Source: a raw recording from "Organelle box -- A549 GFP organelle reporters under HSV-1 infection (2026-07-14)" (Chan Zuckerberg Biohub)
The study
Live A549 human lung adenocarcinoma cells, each well carrying one GFP-tagged organelle marker, were left uninfected or infected with mCherry-tagged herpes simplex virus 1 at MOI 3 and filmed by spinning-disk confocal every 3 h.

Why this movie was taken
It is one uninfected control field (well A2) among 18 control and 32 infected fields with this marker, collected for comparison and not chosen for what it shows; it may be uneventful. Top left: GFP, labelled EDC4 (P-bodies) by the archive, but this name is doubtful: the pattern matches ATG101 (autophagosome formation sites) on other plates, so lines may have been swapped. Top right: label-free phase. Bottom left: virus mCherry channel (no virus added here). Bottom right: Hoechst (DNA). Seven frames, at 0 to 18 h after virus was added to the infected wells; 0.351 µm per pixel. GFP is a maximum projection that may not span the whole cell depth; the other panels are single planes. Fluorescence is shown with gamma 0.7 and fixed contrast; the brightest parts can saturate. Bleaching, drift and focus are uncorrected. Cells can move, divide or detach unseen between frames.

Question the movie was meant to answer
Without virus, how do the GFP pattern, the cells and their nuclei look over 18 h, and does anything change?

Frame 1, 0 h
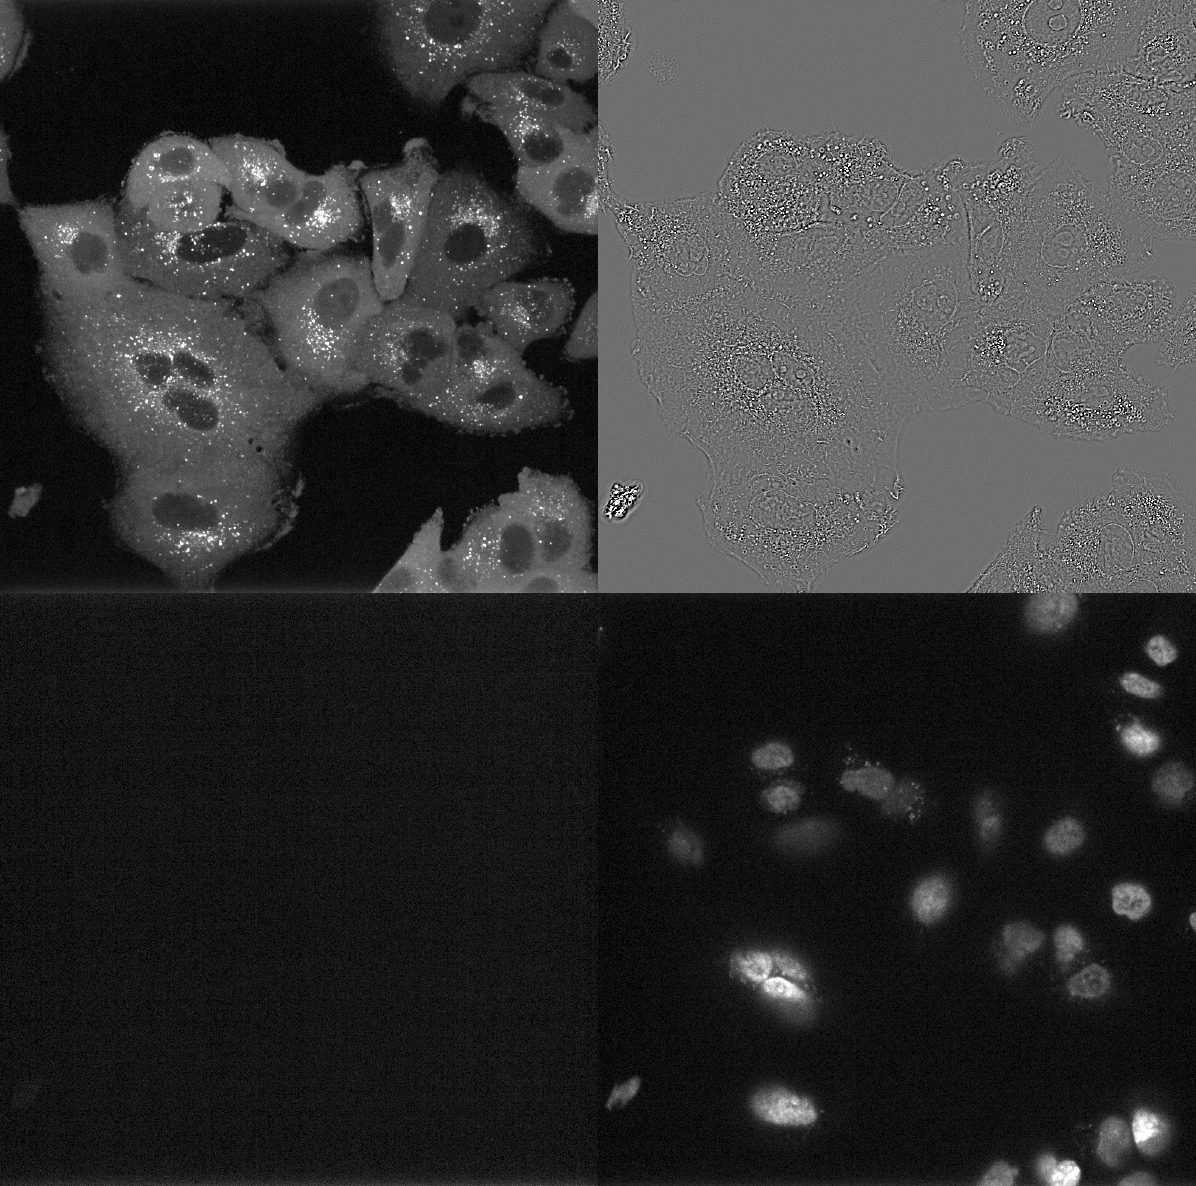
These are A549 lung carcinoma cells, an epithelial-like line that grows in adherent islands, and here they set the virus-free baseline for organelle changes in the HSV-1 wells. The tagged protein divides between a diffuse cytosolic pool, largely kept out of the nuclei, and many bright puncta. In most cells these puncta crowd on one side of the nucleus, with fewer scattered outward. If the tag is EDC4, the puncta would be P-bodies, where decapping factors and repressed mRNAs gather. If it is ATG101, a subunit of the ULK1 complex that starts autophagy, they would be autophagosome formation sites. P-bodies are usually fewer and more dispersed, so such crowding, probably around the Golgi and centrosome where endolysosomes also collect, sits somewhat better with a membrane-linked pool, but it cannot identify the protein.

The cells look alive and attached: they are spread, touch their neighbours and have intact interphase nuclei, with no clear mitosis. One very large cell holds three closely packed nuclei ringed by puncta, probably after failed cytokinesis or fusion. Faint Hoechst dots outside some nuclei may be dye held in lysosomes. A small, shrunken, refractile body apart from the island is probably a dying cell or remnant; its trace of mCherry-channel signal is likely autofluorescence, as cells there are dark.

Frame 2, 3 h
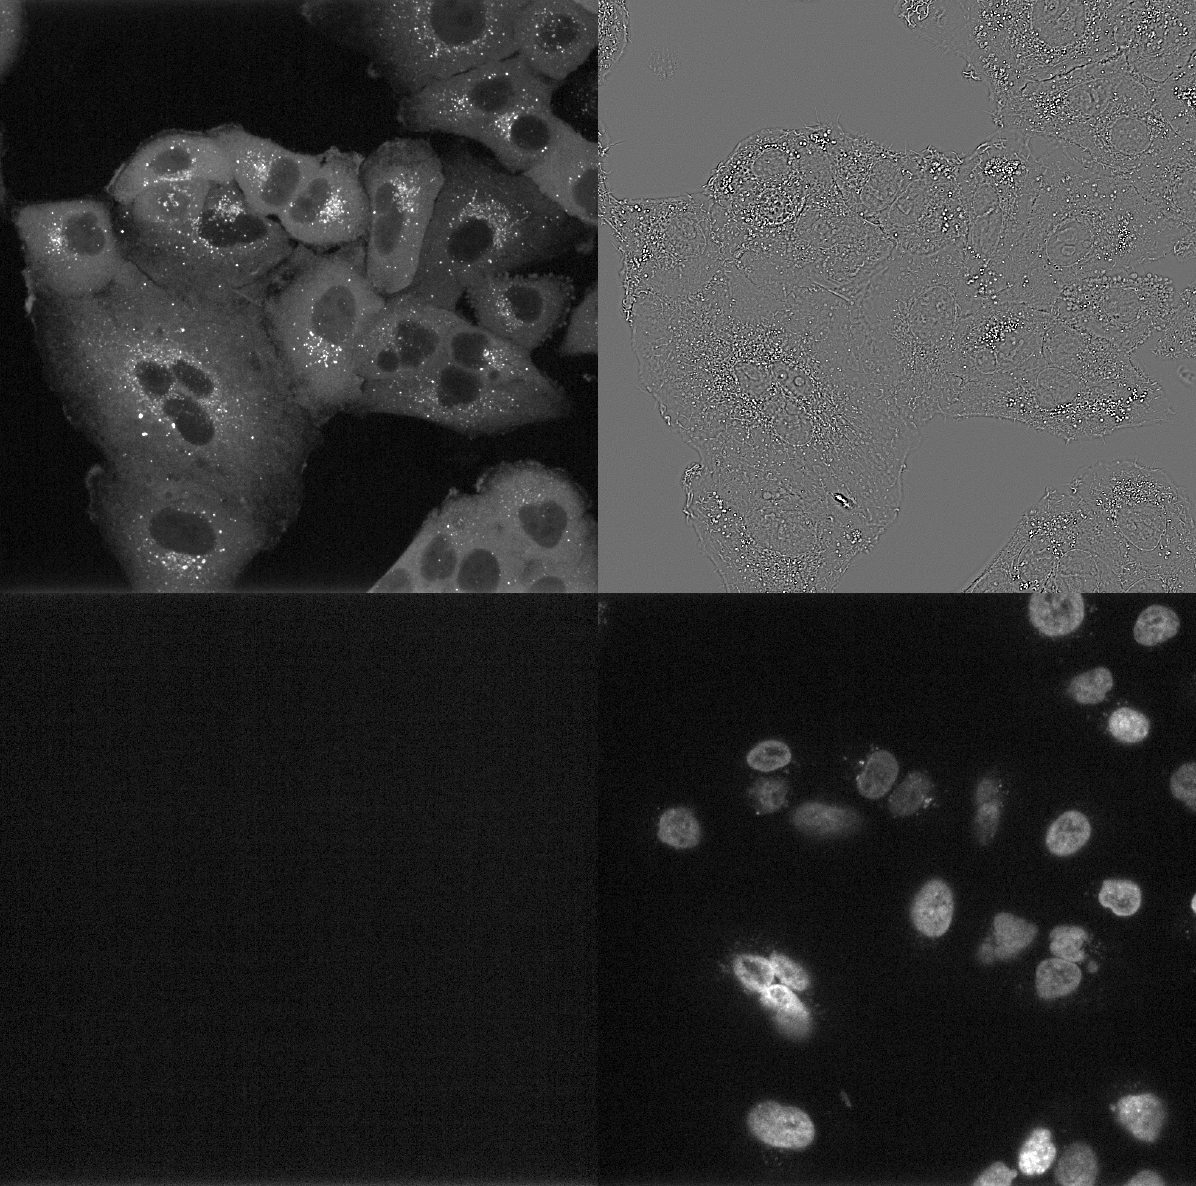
Over these 3 h the uninfected cells keep crawling and spreading, and the island becomes more cohesive. The tall cell on its upper edge draws in its narrow knob and broadens, the group above meets the island, and the notch in the neighbouring island fills. No cell is in mitosis, and the mCherry channel stays dark. The detached refractile body has left its place; a thinner refractile, Hoechst-positive sliver, possibly the same remnant drifting, now lies over the junction of the giant cell and the cell below it.

The tagged puncta stay perinuclear but lose their brightest members, especially around the three nuclei and in the neighbouring island. Bright puncta across the field fall by about 40%. Two other uninfected fields lose 20 to 30% over the same interval while their diffuse tag drops only about 5%, so bleaching alone is a poor explanation. Assemblies probably dissolved or turned over as handling stress eased, although a focus shift could still contribute. In one upper cell, the puncta cluster has moved from one end of the nucleus to its upper flank, suggesting transport or a reoriented centrosome.

Small DNA-containing bodies beside some nuclei, which exclude the tag, are probably micronuclei or nuclear lobes.

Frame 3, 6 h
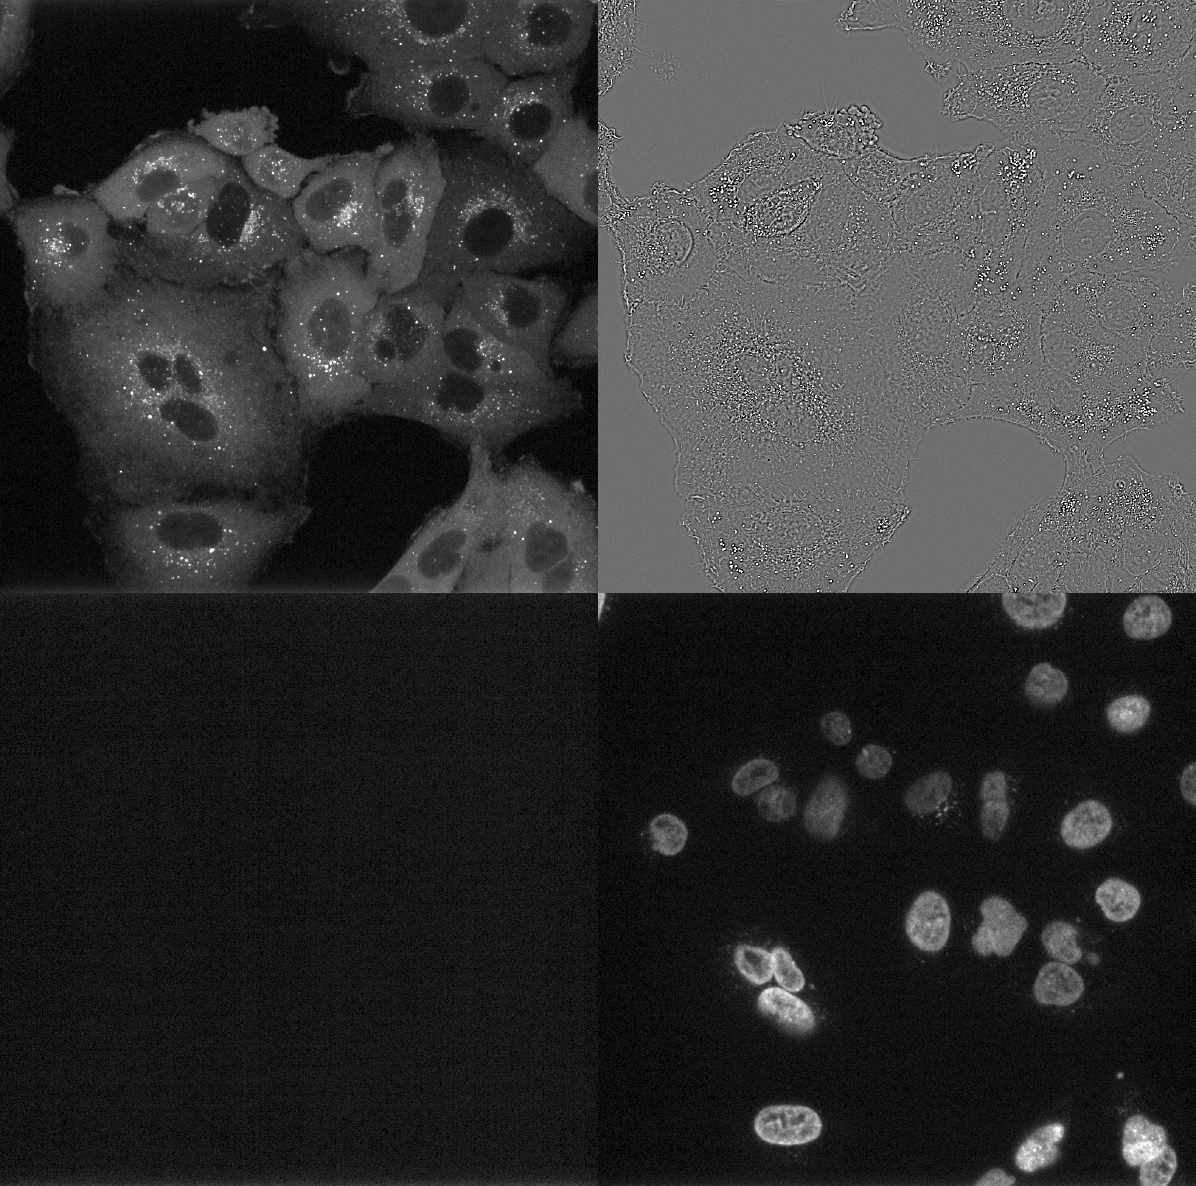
One cell on the island's upper edge has very probably divided between frames, so this control population is still cycling. Where one oval nucleus lay at 3 h there are now two smaller, rounder nuclei of similar size, each in its own small cell. This fits daughters that have finished cytokinesis and reformed their nuclei. Both carry cytosolic tag and some puncta, and the outer one has a ruffled, granular margin, probably because it is respreading. Mitosis itself was not captured.

The cells also keep migrating and making contacts: the neighbouring island now reaches the main one through a narrow bridge, and the upper group advances over bare substrate.

Puncta persist near most nuclei, at about the 3 h level across the field. In the neighbouring island they remain about half as many as at 0 h and mostly fine, so the drop there has not reversed. Its nuclei are sharp, which makes a passing focus lapse less likely, though moving cells make this a rough comparison. In the upper cell whose cluster shifted by 3 h, the nucleus has turned and the cluster now lies on its opposite flank, as if the perinuclear pool is being carried around the nucleus. Below the trinucleate cell, the dense cluster has become sparser and more scattered, possibly through transport or turnover. The trinucleate cell remains intact, and the mCherry channel stays dark.

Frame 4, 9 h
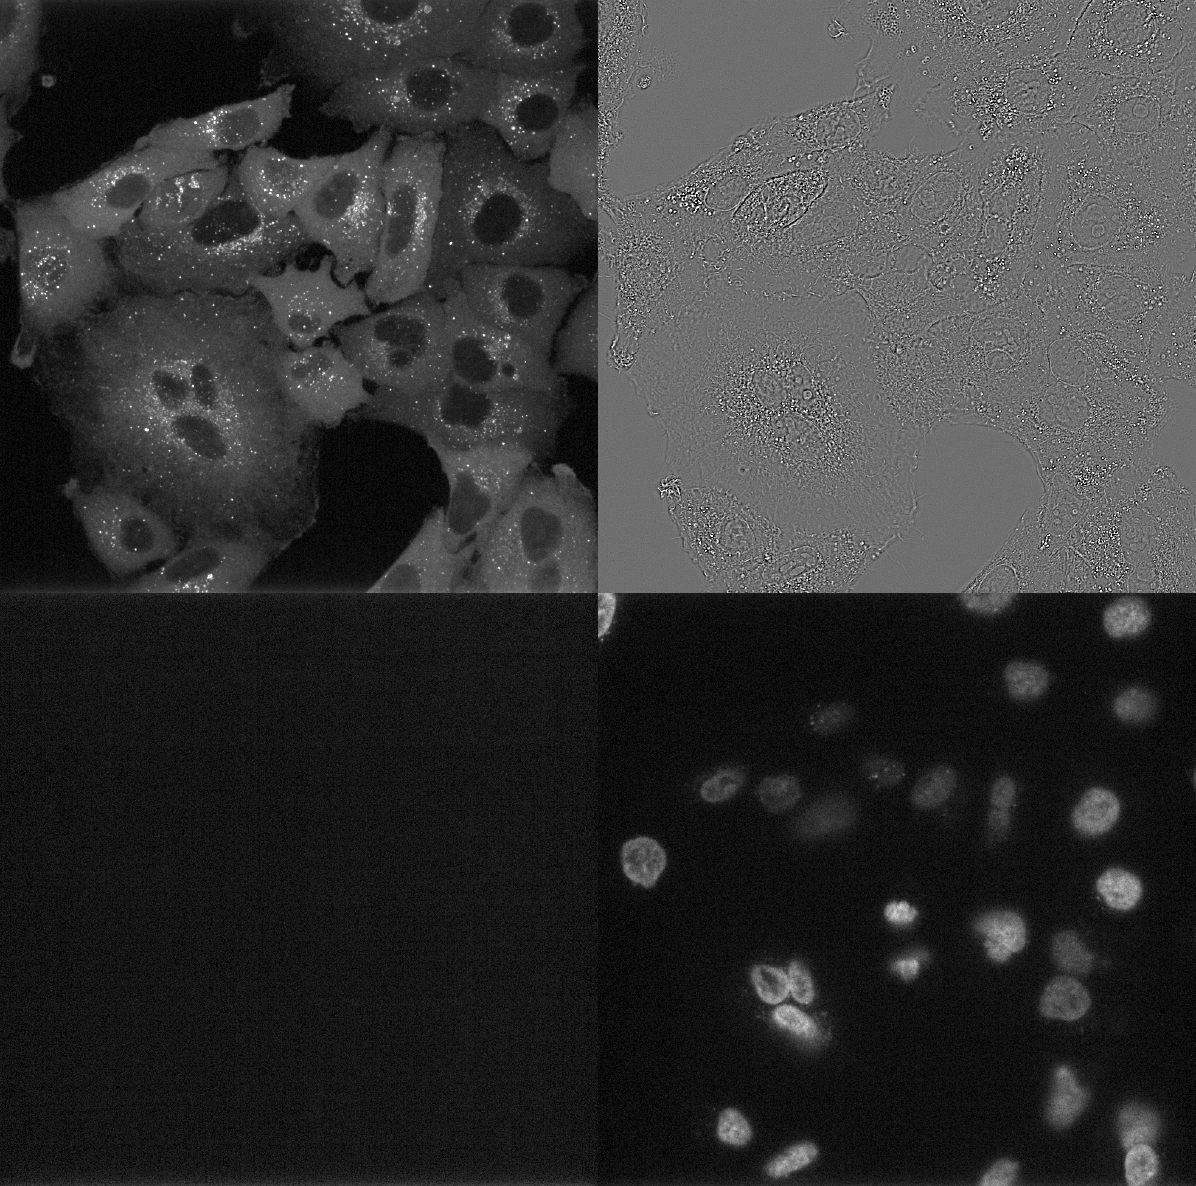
Two more cells have very probably divided, so the uninfected island is still proliferating. Between the trinucleate cell and the cell with the lobed nucleus, one large oval nucleus at 6 h has been replaced by two small, compact, Hoechst-bright nuclei. Each sits in its own small cell, one spiky with gaps around it, the other rounder. This fits daughters just out of mitosis, with chromatin still condensed and adhesions still re-forming; dying fragments are less likely, as both cells keep cytosolic tag and discrete puncta. Below the trinucleate cell, two smaller, separate nucleated cells now replace one, and look further along in respreading.

The daughters seen at 6 h support that division: the outer one has lost its ruffled margin and flattened along the island edge. Migration continues too, as a cell and its nucleus now occupy the narrow bridge between islands.

Puncta are present in all these daughters, either inherited or rebuilt. The trinucleate cell is unchanged, and mCherry stays dark. Fainter upper nuclei probably reflect focus.

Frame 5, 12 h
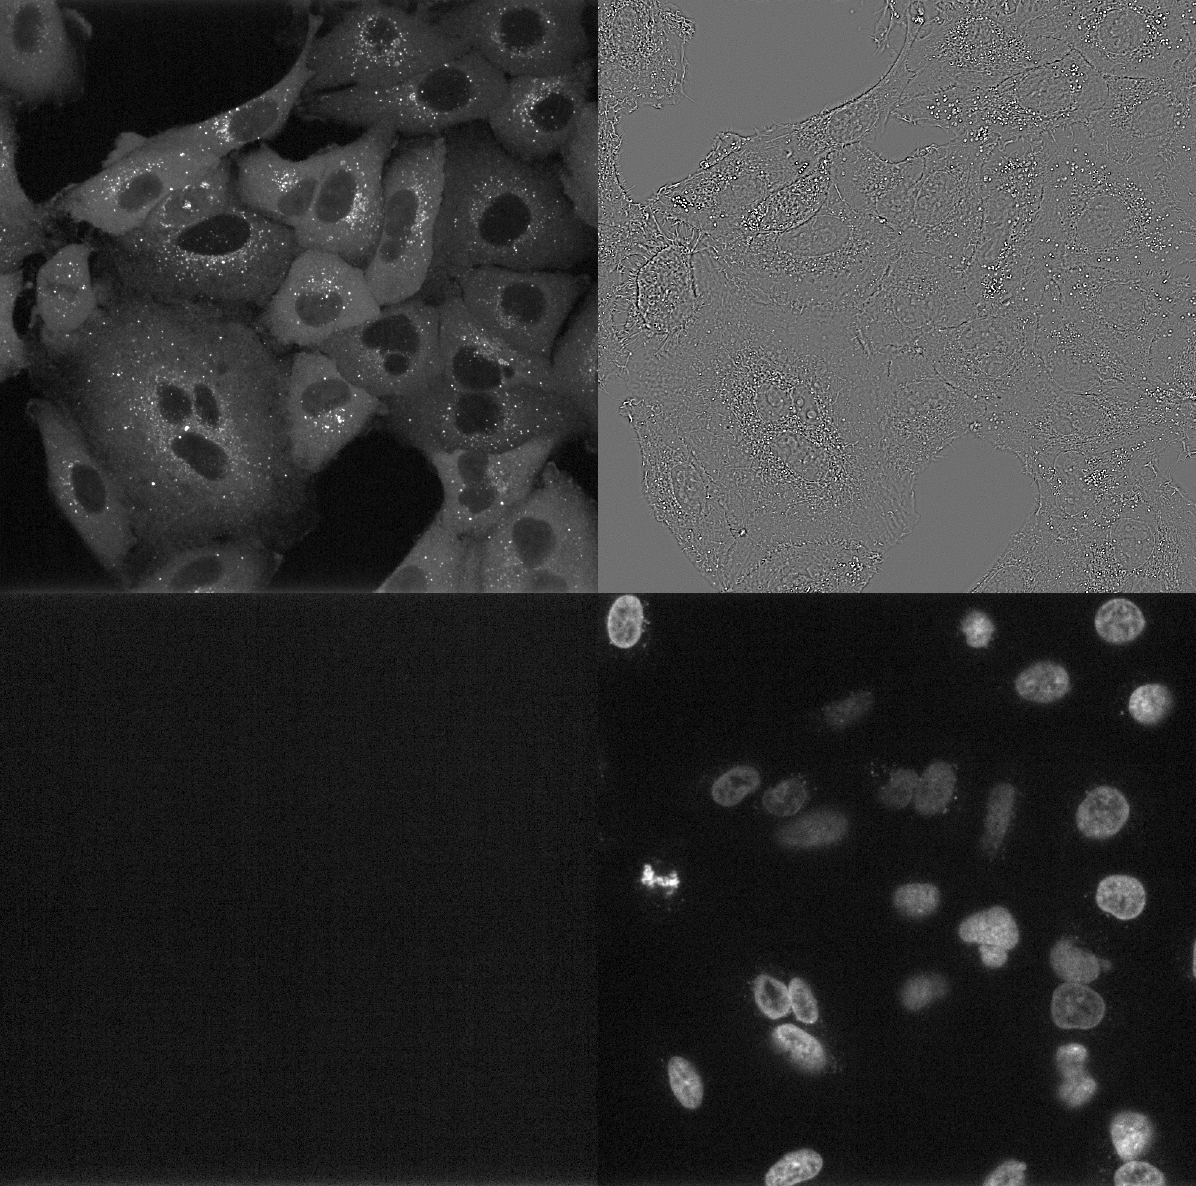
The island keeps cycling, and this time a mitosis is very probably caught directly. At the left edge, beside the trinucleate cell, a broad cell with a round interphase nucleus at 9 h has contracted, and its Hoechst signal has collapsed into a bright, uneven band. This fits chromosomes in prometaphase or an imperfect metaphase; early death remains possible, but the cell is neither blebbing nor fragmented. Its perinuclear cluster has given way to mostly diffuse tag, with fewer, smaller puncta scattered on both sides of the chromosome band. In other work, P-bodies disassemble as cells prepare to divide (PMC3534667), and autophagy initiation is repressed in mitosis (PMC7138195), although another study reports that mitotic phosphorylation of ULK1-ATG13 promotes autophagy (PMC7282624). The change therefore does not settle the tag's identity.

A second division has probably been completed in the upper group: the very large nucleus at its edge has given way to a compact, coarse-textured one about half the size, closely ringed by puncta in the same territory. Its sister would lie outside the field.

Both compact daughters from 9 h have spread, and their nuclei are larger and smoother with puncta alongside, supporting division over death. An upper-edge cell now stretches a thin process to the upper group. Below the island's lobed nuclei, another interphase nucleus looks more constricted, probably reshaped rather than dividing, as its chromatin is uncondensed. The trinucleate cell persists; mCherry stays dark.

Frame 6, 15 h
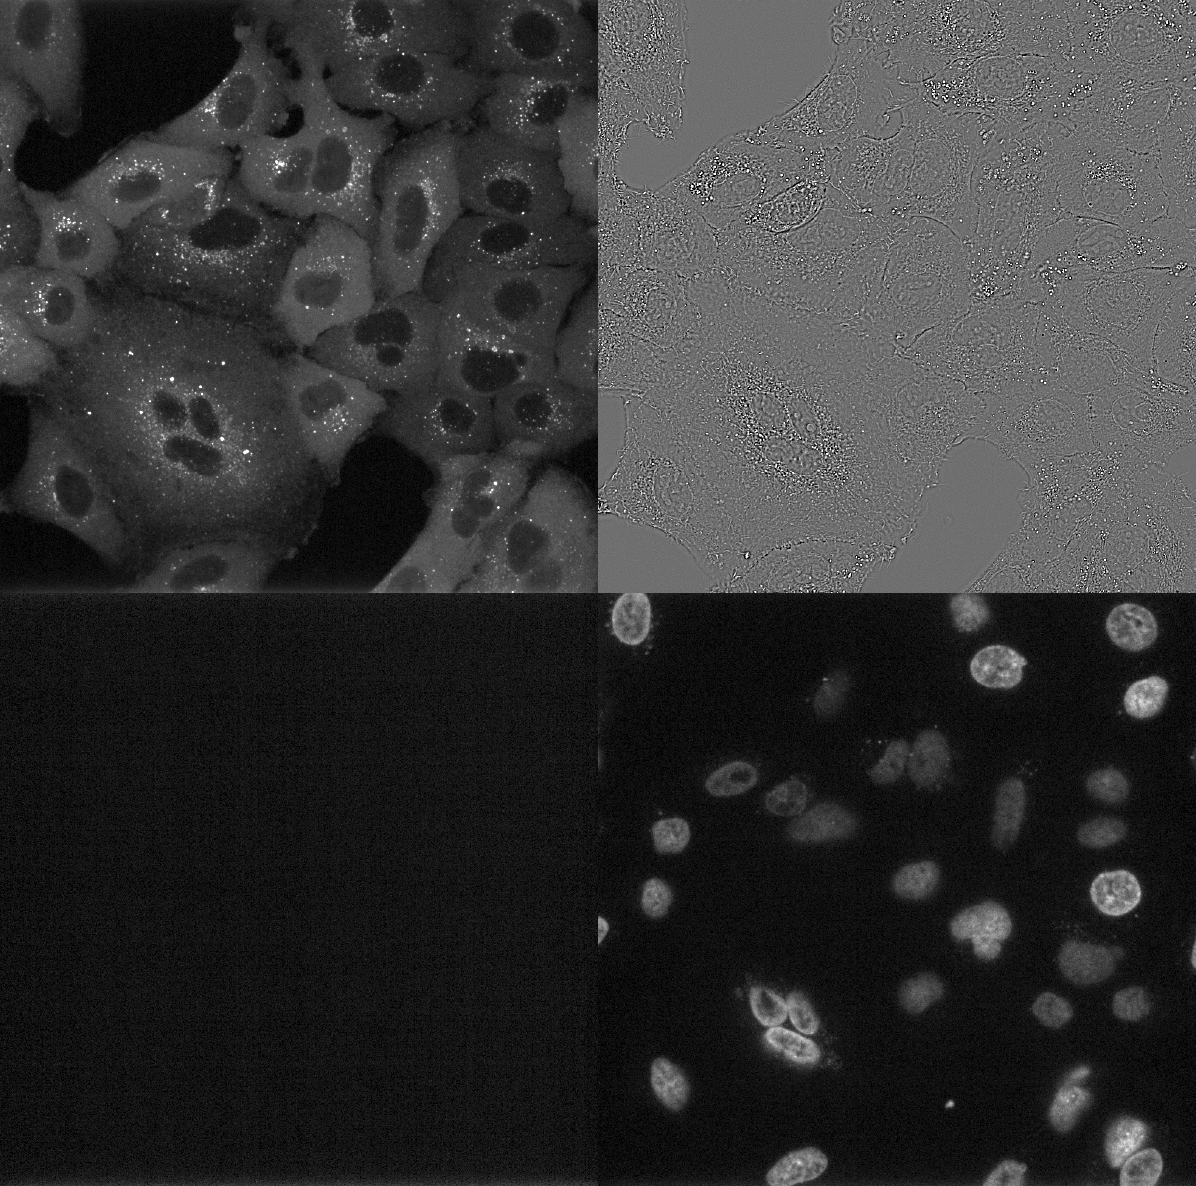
Three cells have very probably divided in this interval. The condensed cell beside the trinucleate giant at 12 h is now two small neighbours with round, uncondensed nuclei, so it was in mitosis rather than dying. Both daughters carry bright puncta on one side of the nucleus, so the mostly diffuse tag at 12 h was a temporary, probably mitotic, state. The puncta returned within 3 h, which either candidate protein could do.

On the right of the island, one large round nucleus has been replaced by two smaller ones in adjacent cells. Lower down, the cell beneath a lobed nucleus has likewise given way to two well-separated daughters, already flattened, with puncta beside their nuclei.

The constricted nucleus has become more twisted, with coarse puncta around its lobes, but has not divided. The upper-edge cell has shortened and broadened while staying in contact with the upper group. The trinucleate cell persists, and mCherry stays dark.

